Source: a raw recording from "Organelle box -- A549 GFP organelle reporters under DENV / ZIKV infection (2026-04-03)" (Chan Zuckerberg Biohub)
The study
Live A549 human lung adenocarcinoma cells, each well carrying one GFP-tagged organelle marker, were imaged in 3D every 6 h on a spinning-disk confocal in two uninfected wells, a dengue-virus well and a Zika-virus well.

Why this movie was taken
It is one of 9 fields from the dengue well (C6) for this marker, part of a systematic collection covering six organelle markers and not chosen for what it shows; it may be uneventful. Left panel: GFP-tagged MAP1LC3B, a marker for autophagosomes, as a maximum projection that may not span the cells' whole depth, reduced in size, gamma 0.7, brightest parts possibly saturated. Right panel: label-free phase of the same field, one plane. Scale 0.352 µm per pixel. Only 4 frames, at 0, 6, 12 and 18 h after the first; filming began a few hours after virus was added (exact delay and dose not given). No channel reports which cells are infected. Cells can move, divide or detach unseen between frames. Contrast is fixed across this marker's movies; bleaching, drift and focus are not corrected. Fields of one well may overlap and are not independent replicates. Zika and uninfected movies exist for comparison.

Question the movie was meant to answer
Does the amount or distribution of the MAP1LC3B signal, or the cells' appearance in phase, change over 18 h in a dengue-exposed well, and if so in which cells?

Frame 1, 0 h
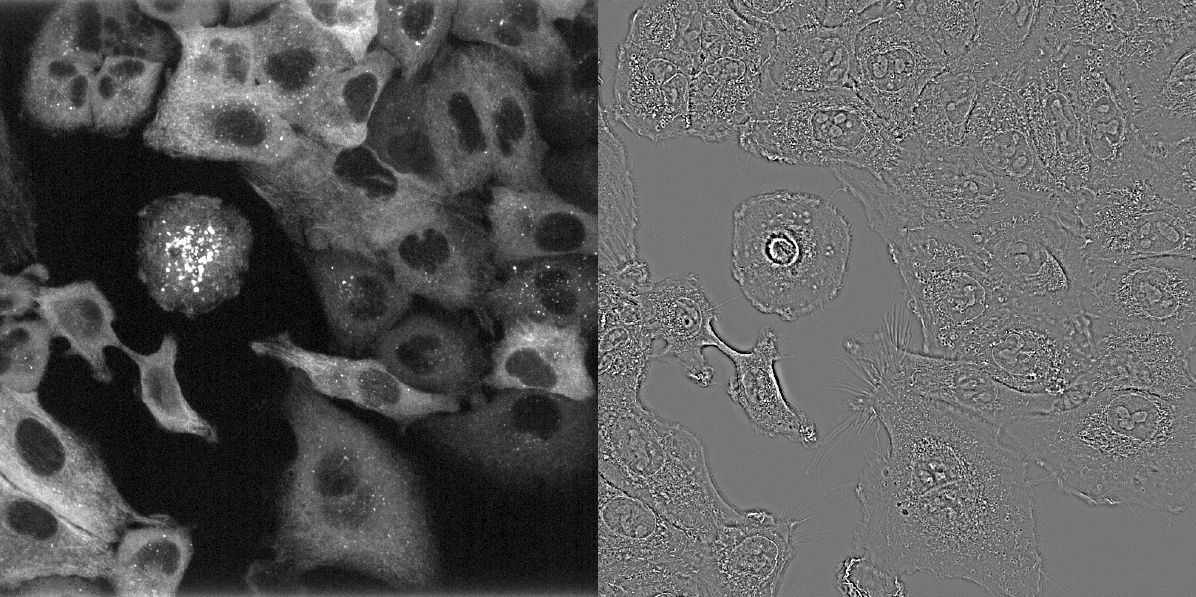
These A549 lung epithelial cells carry GFP on LC3B, a small protein that mostly floats in the cytosol until autophagy machinery attaches it to lipid on a growing autophagosome membrane. Free LC3B gives a haze and the lipidated form gives puncta; after fusion with lysosomes, acid dims GFP and proteases degrade LC3B. More puncta can therefore mean faster formation or blocked clearance. In other work, dengue virus, which replicates on remodelled ER, engages autophagy, including turnover of lipid droplets [PMC3185800], so the experiment asks whether this balance shifts.

A few hours after virus addition, most cells are at what looks like a low autophagosome load: LC3B is diffuse around darker nuclei, with scattered small puncta. Haze differs between neighbours, probably through reporter expression or cell thickness. The epithelial sheet is well spread, its free edges bearing fine protrusions or retraction fibres, and two small cells remain joined by a thin strand, perhaps after division.

One isolated, disc-shaped cell differs sharply: large LC3B puncta crowd its centre. It is attached and spread, with a thin ruffled margin, so it is not visibly dying. LC3B outlines no ordinary nucleus, and phase shows a refractile ringed body about 10 µm across among the puncta, which could be a compact nucleus in a thick cell centre or something engulfed. Active autophagy, stalled autophagosomes and LC3B aggregates are all possible. Nothing reports infection, so dengue cannot be assigned as the cause.

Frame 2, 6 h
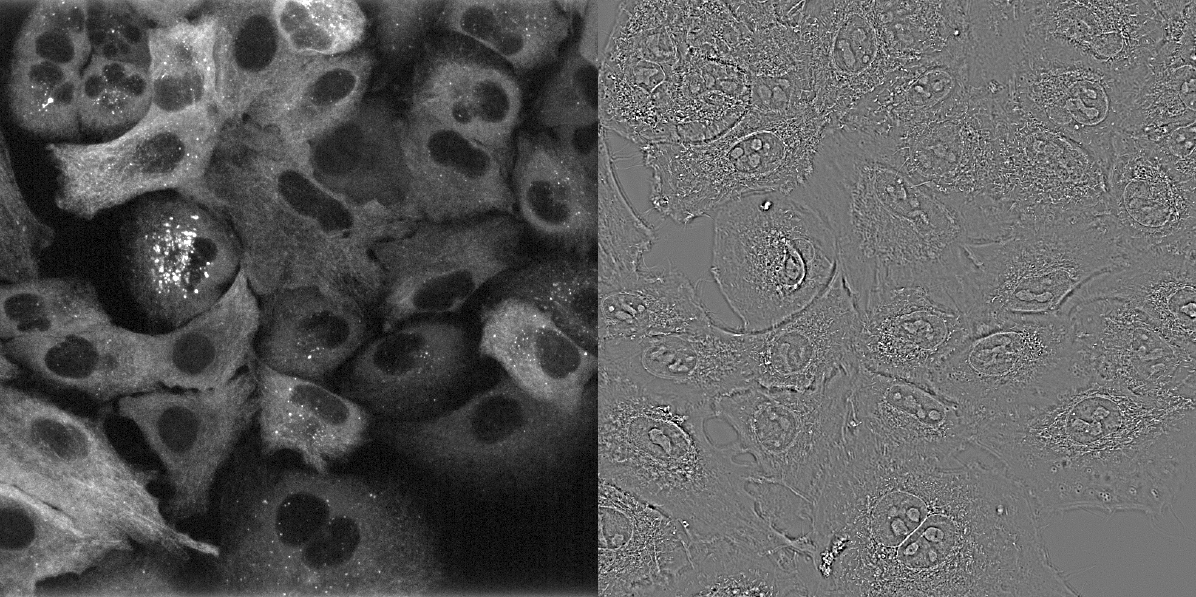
The heavily punctate cell has spread, and its autophagosome load remains high. It is about a fifth larger, with a broad thin margin, and a dark nucleus-like area has become evident beside its LC3B puncta, while phase still shows a refractile-rimmed body there. In other work LC3 puncta last about half an hour [PMC7138195], so a load this high at both times suggests sustained formation, poor lysosomal clearance or stable LC3B aggregates; individual puncta cannot be followed across six hours.

A compact pair of cells with lobed or multiple nuclei has gained bright clustered puncta close to those nuclei, having shown few before. Most other cells still hold diffuse LC3B with sparse puncta, so the change is confined to individual cells. Dengue could contribute, but so could ordinary stress or differences in reporter level.

Meanwhile the epithelium has filled much of the gap. The two small strand-linked cells have probably become the flattened cells now occupying it, consistent with respreading after division.

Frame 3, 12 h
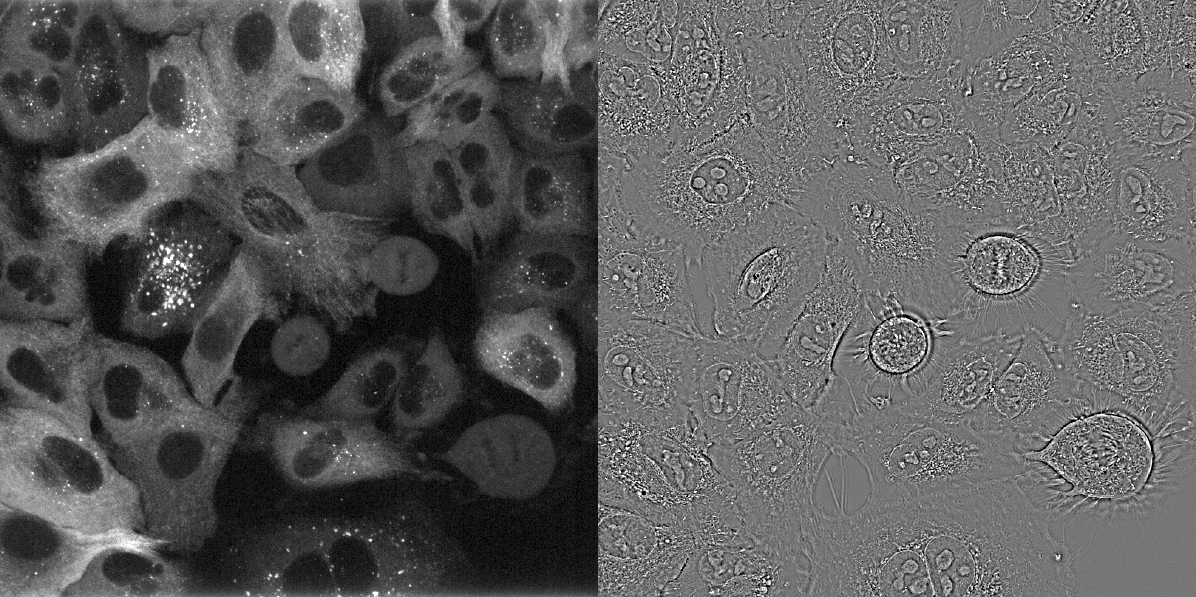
Part of this epithelium is dividing. Three cells have rounded up, staying anchored by radiating retraction fibres. One shows a bar consistent with a metaphase plate, excluding LC3B and visible in phase. The largest holds two parallel bars that exclude LC3B, roughly 10 µm apart, as expected of sister chromosome sets separating in anaphase. The smallest shows only a short, faint oblique band, perhaps a tilted plate, so its mitosis is probable. LC3B is nearly uniform in all three, with almost no puncta. In other work autophagosome formation is shut down during mitosis and restored once division is complete [PMC7138195], though rounding also carries cytoplasm beyond the imaged depth. A close pair of small cells nearby probably arose from an unseen division.

The heavily punctate cell persists, its LC3B bodies now spread more widely beside its nucleus, which argues against imminent death. Bright puncta have also become more conspicuous in some other interphase cells, including the large binucleate one, while many remain mostly diffuse. That could reflect more autophagosome formation or slower clearance; dengue is possible, but infection is unmarked, and continued division shows that cells in this field are not broadly failing.

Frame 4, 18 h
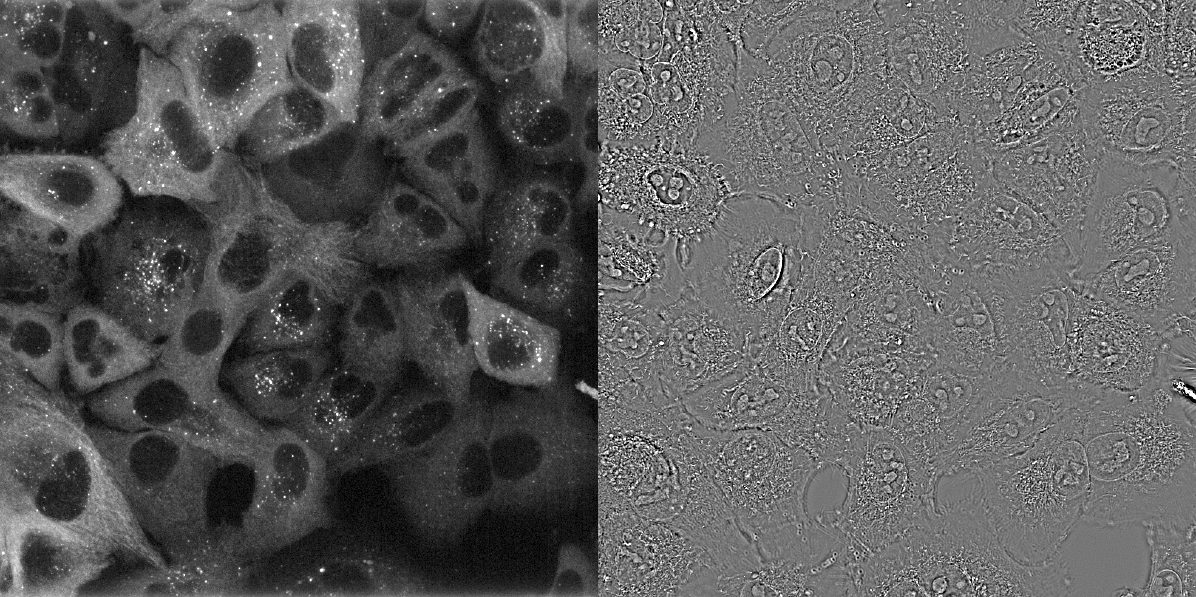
The dividing cells have left mitosis, and autophagosomes have become conspicuous in more of the epithelium. None of the three rounded cells remains. Where the largest stood, two broad cells now lie side by side, each with one nucleus, a boundary between them in phase and organelles gathered on opposite sides; these are probably its daughters after completed cytokinesis. The sheet has nearly closed.

Outside the heavily punctate cell, clear LC3B puncta have risen about 1.7-fold since 12 h. Dense clusters lie beside the nuclei of several small cells, including two where the smallest rounded cell stood, probably its daughters. Autophagosome formation resuming after mitosis would fit, as would slow clearance. Mitotic exit alone is not enough, because the large daughters and the cells near the former metaphase cell hold few puncta.

The heavily punctate cell has not clearly spread further, but its LC3B bodies are smaller and dimmer, covering less than half their earlier area. Partial clearance is likely, weakening the idea of permanently stalled aggregates, though focus may contribute. The compact multinucleate cell still in view keeps its clusters.

Two other cells look coarsely granular in phase, one with retraction fibres at a drawn-in edge, so stress or early rounding is possible. Many cells stay diffuse. Crowding, cell cycle or dengue could explain this patchwork, and nothing marks infection.

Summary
LC3B is mostly soluble in these A549 cells and becomes punctate when attached to autophagosome membranes, so puncta reflect the balance between formation and lysosomal clearance. At 0 h most cells held diffuse LC3B with sparse puncta, apart from one isolated, heavily punctate cell in a gap in the sheet. By 6 h that cell had spread, a compact pair with lobed or multiple nuclei had gained clustered puncta, and cells had filled much of the gap. At 12 h three cells were rounded, one at a metaphase-like plate and the largest apparently in anaphase, with almost no puncta. By 18 h spread interphase cells occupied their places, with two probable daughters where the largest had stood. Puncta rose most between 12 and 18 h, including in several small cells beside their nuclei. The compact cell still in view kept its clusters, while the heavily punctate cell looked partly cleared. Autophagosome load thus changed cell by cell, with a late overall rise, in an epithelium that kept spreading and dividing.

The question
The movie answers partly. LC3B distribution changed: outside the heavily punctate cell, clear puncta numbered about 170, 160, 180 and 310 at the four times, in some interphase cells while many neighbours stayed diffuse. Total LC3B amount cannot be judged, given expression differences, rounding, focus and bleaching. In phase, cells spread, rounded for mitosis and filled the gap; two looked coarsely granular at 18 h, without widespread death.

In three dengue fields, including this one, the density of puncta standing well above their cell's haze rose 2.3- to 2.7-fold over 18 h, against 1.1- to 1.3-fold in three uninfected fields. By absolute brightness the groups overlap, because one uninfected field doubled. A dengue contribution is therefore suggested, not shown: the dengue fields share one well, and infection is unmarked.

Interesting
First, the heavily punctate cell began with a refractile ringed body that persisted as a lens-shaped body about 20 µm long, overlapping a nucleus-like area, while puncta shrank by 18 h. It may be a compact nucleus that flattened, or an engulfed cell. The first is plausible, engulfment speculative. Imaging every 10 minutes with DNA, lysosome and membrane dyes, plus tandem mCherry-GFP-LC3B, would test both.

Second, several cells have two or lobed nuclei, including a large binucleate cell already so at 0 h, yet the largest mitotic cell apparently completed cytokinesis. Multinucleate cells may come from occasional failed divisions, common enough in cancer lines to need no virus. I am confident of multiple nuclei in some cells, not of their origin. Labelled histones and membranes, filmed in all wells, would show it.

Third, rounded cells held almost no puncta, while two probable daughters of the smallest were rich in them six hours later and the largest cell's daughters were not. In other work autophagosome formation stops in mitosis and resumes afterwards [PMC7138195], but that alone cannot explain unequal daughters; confidence is low because lineage was unseen. Lineage tracking through full-depth stacks, with an early autophagosome marker and with and without bafilomycin, would separate renewed formation from slow clearance.

